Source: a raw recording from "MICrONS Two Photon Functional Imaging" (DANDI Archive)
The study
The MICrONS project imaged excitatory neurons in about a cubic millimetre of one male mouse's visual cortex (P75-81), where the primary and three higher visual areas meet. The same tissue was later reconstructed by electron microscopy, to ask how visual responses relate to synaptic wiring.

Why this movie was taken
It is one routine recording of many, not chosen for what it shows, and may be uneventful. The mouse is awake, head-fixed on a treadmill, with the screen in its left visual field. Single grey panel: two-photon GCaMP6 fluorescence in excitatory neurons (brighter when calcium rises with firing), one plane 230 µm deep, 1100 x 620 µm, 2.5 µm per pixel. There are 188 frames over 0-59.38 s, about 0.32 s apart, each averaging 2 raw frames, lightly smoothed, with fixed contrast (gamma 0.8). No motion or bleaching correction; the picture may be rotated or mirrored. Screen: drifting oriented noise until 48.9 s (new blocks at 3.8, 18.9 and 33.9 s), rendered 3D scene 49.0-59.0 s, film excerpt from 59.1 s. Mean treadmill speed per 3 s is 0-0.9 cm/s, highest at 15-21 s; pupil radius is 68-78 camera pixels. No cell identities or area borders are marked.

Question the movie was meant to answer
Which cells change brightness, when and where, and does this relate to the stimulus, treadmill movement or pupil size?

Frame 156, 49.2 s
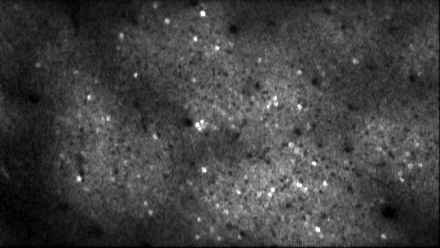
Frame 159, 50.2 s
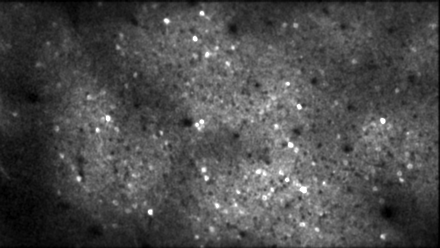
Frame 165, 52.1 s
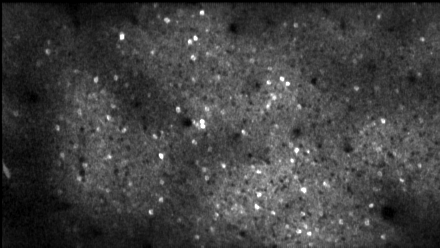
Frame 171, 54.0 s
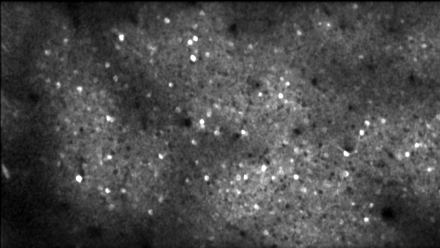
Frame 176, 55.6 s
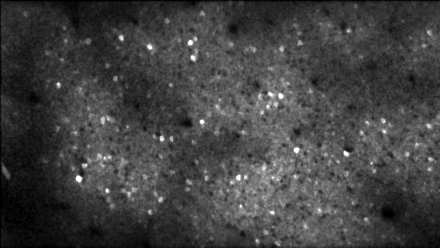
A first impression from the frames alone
The 3D scene coincides with a large, lasting rise carried mostly by cells quiet during the noise. The frames show the neuropil jump by about a quarter between 48.9 and 49.2 s, peak near 50.5 s, and stay above the usual noise level even in the 52.7 s lull. About two thirds of the cells active in the scene had not been active before. A higher overall gain would brighten the same cells, so the turnover points to new drive (inference). The cause is unproven: a bout was already building from 47.3 s, this is a single onset, and scene onsets in three other recordings from this mouse gave no consistent rise. Pupil averaged only 70 at the onset but grew to 75-78, so arousal may have helped sustain the rise. Screen light reaching the detector is another possible source of the one-frame step, but it would not switch individual somata on one after another.

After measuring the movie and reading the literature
New scene comes with different active cells
When the screen changed once from drifting noise to a computer-rendered scene, this patch of mouse visual cortex became about a quarter brighter for ten seconds and 256 of 384 cells then active had not passed our activity threshold before; known stimulus preferences predict such a swap, while the brightening was absent at four other scene starts.

The tests that would prove cause, repeats of this clip and many onsets at matched prior activity, could not be run here. The check that could be run went against a general effect: 0 of 4 usable scene onsets in three other recordings show the same time-locked lasting rise (ratios 0.94, 1.30, 1.10, 0.75), and 29 clip onsets over six movies sit at chance (mean percentile 0.51).

What is seen is one clear event. After 49 s of drifting noise the rendered scene appeared, and the whole plane brightened by 21% in one frame, the largest of 187 steps. It peaked at 3542 against a noise maximum of about 2800 and stayed high, with pulses. A bout was already rising from 47.3 s, but earlier ramps gained at most another 11%, and this one 52%. The median pixel rose as much as the mean, so the brightening is mostly diffuse neuropil and cannot be said to be carried by newly active cells.

The active cells changed as well. Of 384 cells above threshold in the scene, 256 had not been above it before, and 229 of 357 noise-active cells dropped out. Comparing equal numbers of the strongest cells narrows this to 25 of 50, 60 of 100 and 90 of 150, still about twice the noise windows (9-13, 25-28, 45-50). Many new cells had been weakly active: only 99 of 256 stayed below 3 SD. Adjacent ten-second windows overlap 0.23-0.40 within noise and 0.15 at the boundary, about what independent sets would give (0.168). So the shared set is lost, rather than noise cells being avoided.

Gain falls short: tripling the last noise window gives 43-47% new cells. The largest vessel rose by 30 units where its surround rose by 267, excluding screen light as the main cause, although three small vessels showed some excess. Lateral shift stayed within 0.3 pixel and the dark nuclei kept their depth. Pupil was as wide at 24-30 s without such a rise. Averaging and display scaling cannot produce the change of cells.

I conclude that stimulus-selective recruitment is the likely source of the turnover (about 75%), while the size of the brightening is evenly open between the scene (about 50%) and a coincident internal bout (about 45%). Turnover is not special to 3D scenes: natural clips in recording 240 overlap only 0.09-0.22, and recording 237 gave 72% new cells at a noise-to-scene switch without a rise. The nearest paper opened, PMC8397766, found that about 70% of movie-responsive V1 cells did not respond to gratings. Nothing beyond one more instance remains as new.

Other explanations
1. Coincident internal bout or arousal: about 45% as main source of the brightness, under 20% for the turnover. For: the ramp before onset; equal or larger rises elsewhere (1.60 in 237; 1.38 at a film onset in 240); pupil later 75-78. Against: pupil 76-77 at 24-30 s came with medians of 2069-2315; pupil and brightness uncorrelated in 16 noise bins (r=0.08); scene bins 2690-2780 against 2124-2158 predicted.
2. Higher gain in the same cells: under 10% for the turnover. Scaling the last noise window 2-fold gives 31-35% new and 3-fold 43-47%, short of 66%, and noise cells would not drop out (229 of 357, 224 of 385 do). Gain may still lift some weakly active cells over threshold.
3. Screen light: under 2%. Largest vessel +30 units against +267 around it; it and the darkest corner lie on the noise-period line (residuals -8, -16). Against this: three smaller vessels show +58 to +134 excess, read as leakage from neighbouring cells.
4. Focus or lateral shift: under 5%. Shift at most 0.3 px; depth of dark nuclei 0.25-0.26 against 0.26-0.27. Against: structural correlation fell from 0.90-0.94 to 0.80-0.84, which new bright cells would also cause.
5. Slow turnover with time: under 10%; overlap falls with lag, but the boundary value is below all adjacent noise windows.

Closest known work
Nearest: PMC8397766 (opened in passages), mouse V1 excitatory cells, two-photon: movie only 47.7%, grating only 9.1%, both 20.4%, so about 70% of movie-responsive cells were not grating-responsive. Same: naturalistic stimulus engages more cells and a mostly different set. Differs: gratings rather than noise, many trials, V1 only, trial reliability rather than a threshold.
PMC5519560 (opened in passages): visual neuropil responses are more reliable than somatic ones and spatially coherent. Differs: gratings, small fields.
PMC11981942 (opened in passages): same programme, predicts responses to natural video and directional noise; no such onset in the passages read.
PMC7018721 (abstract only): natural images activate sparse V1 subsets.
Left as new: nothing beyond one more instance, in a plane spanning several areas.

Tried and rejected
Screen light, lateral shift, focus change, pure gain, and pupil or treadmill as sufficient causes were tested and found weak. Clipping: 0.03% of pixels in noise, 0.15% in scene, too few to matter. Processing: averaging two raw frames, 0.6 px smoothing, 8-bit gamma and fixed contrast cannot make a plane-wide rise or change which cells are bright; they blur onset order below 0.3 s. The one-minute excerpt does limit the result: it holds one onset, no clip repeat, and 'new' means new within 49 s. Cell candidates are local peaks, not curated cells, and share the activity threshold.
Movie 230 gave only 2-9 active cells per block, so its turnover is unusable. High-activity noise bouts correlate weakly with each other (0.05-0.42), so single-bout turnover is weak evidence. The noise-period maximum of the 3 s/1 s ratio near 47-48 s (1.30-1.48) is the ramp into the scene, with windows reaching the scene in a check, so this ratio does not isolate the onset. Simultaneous fields were not available.

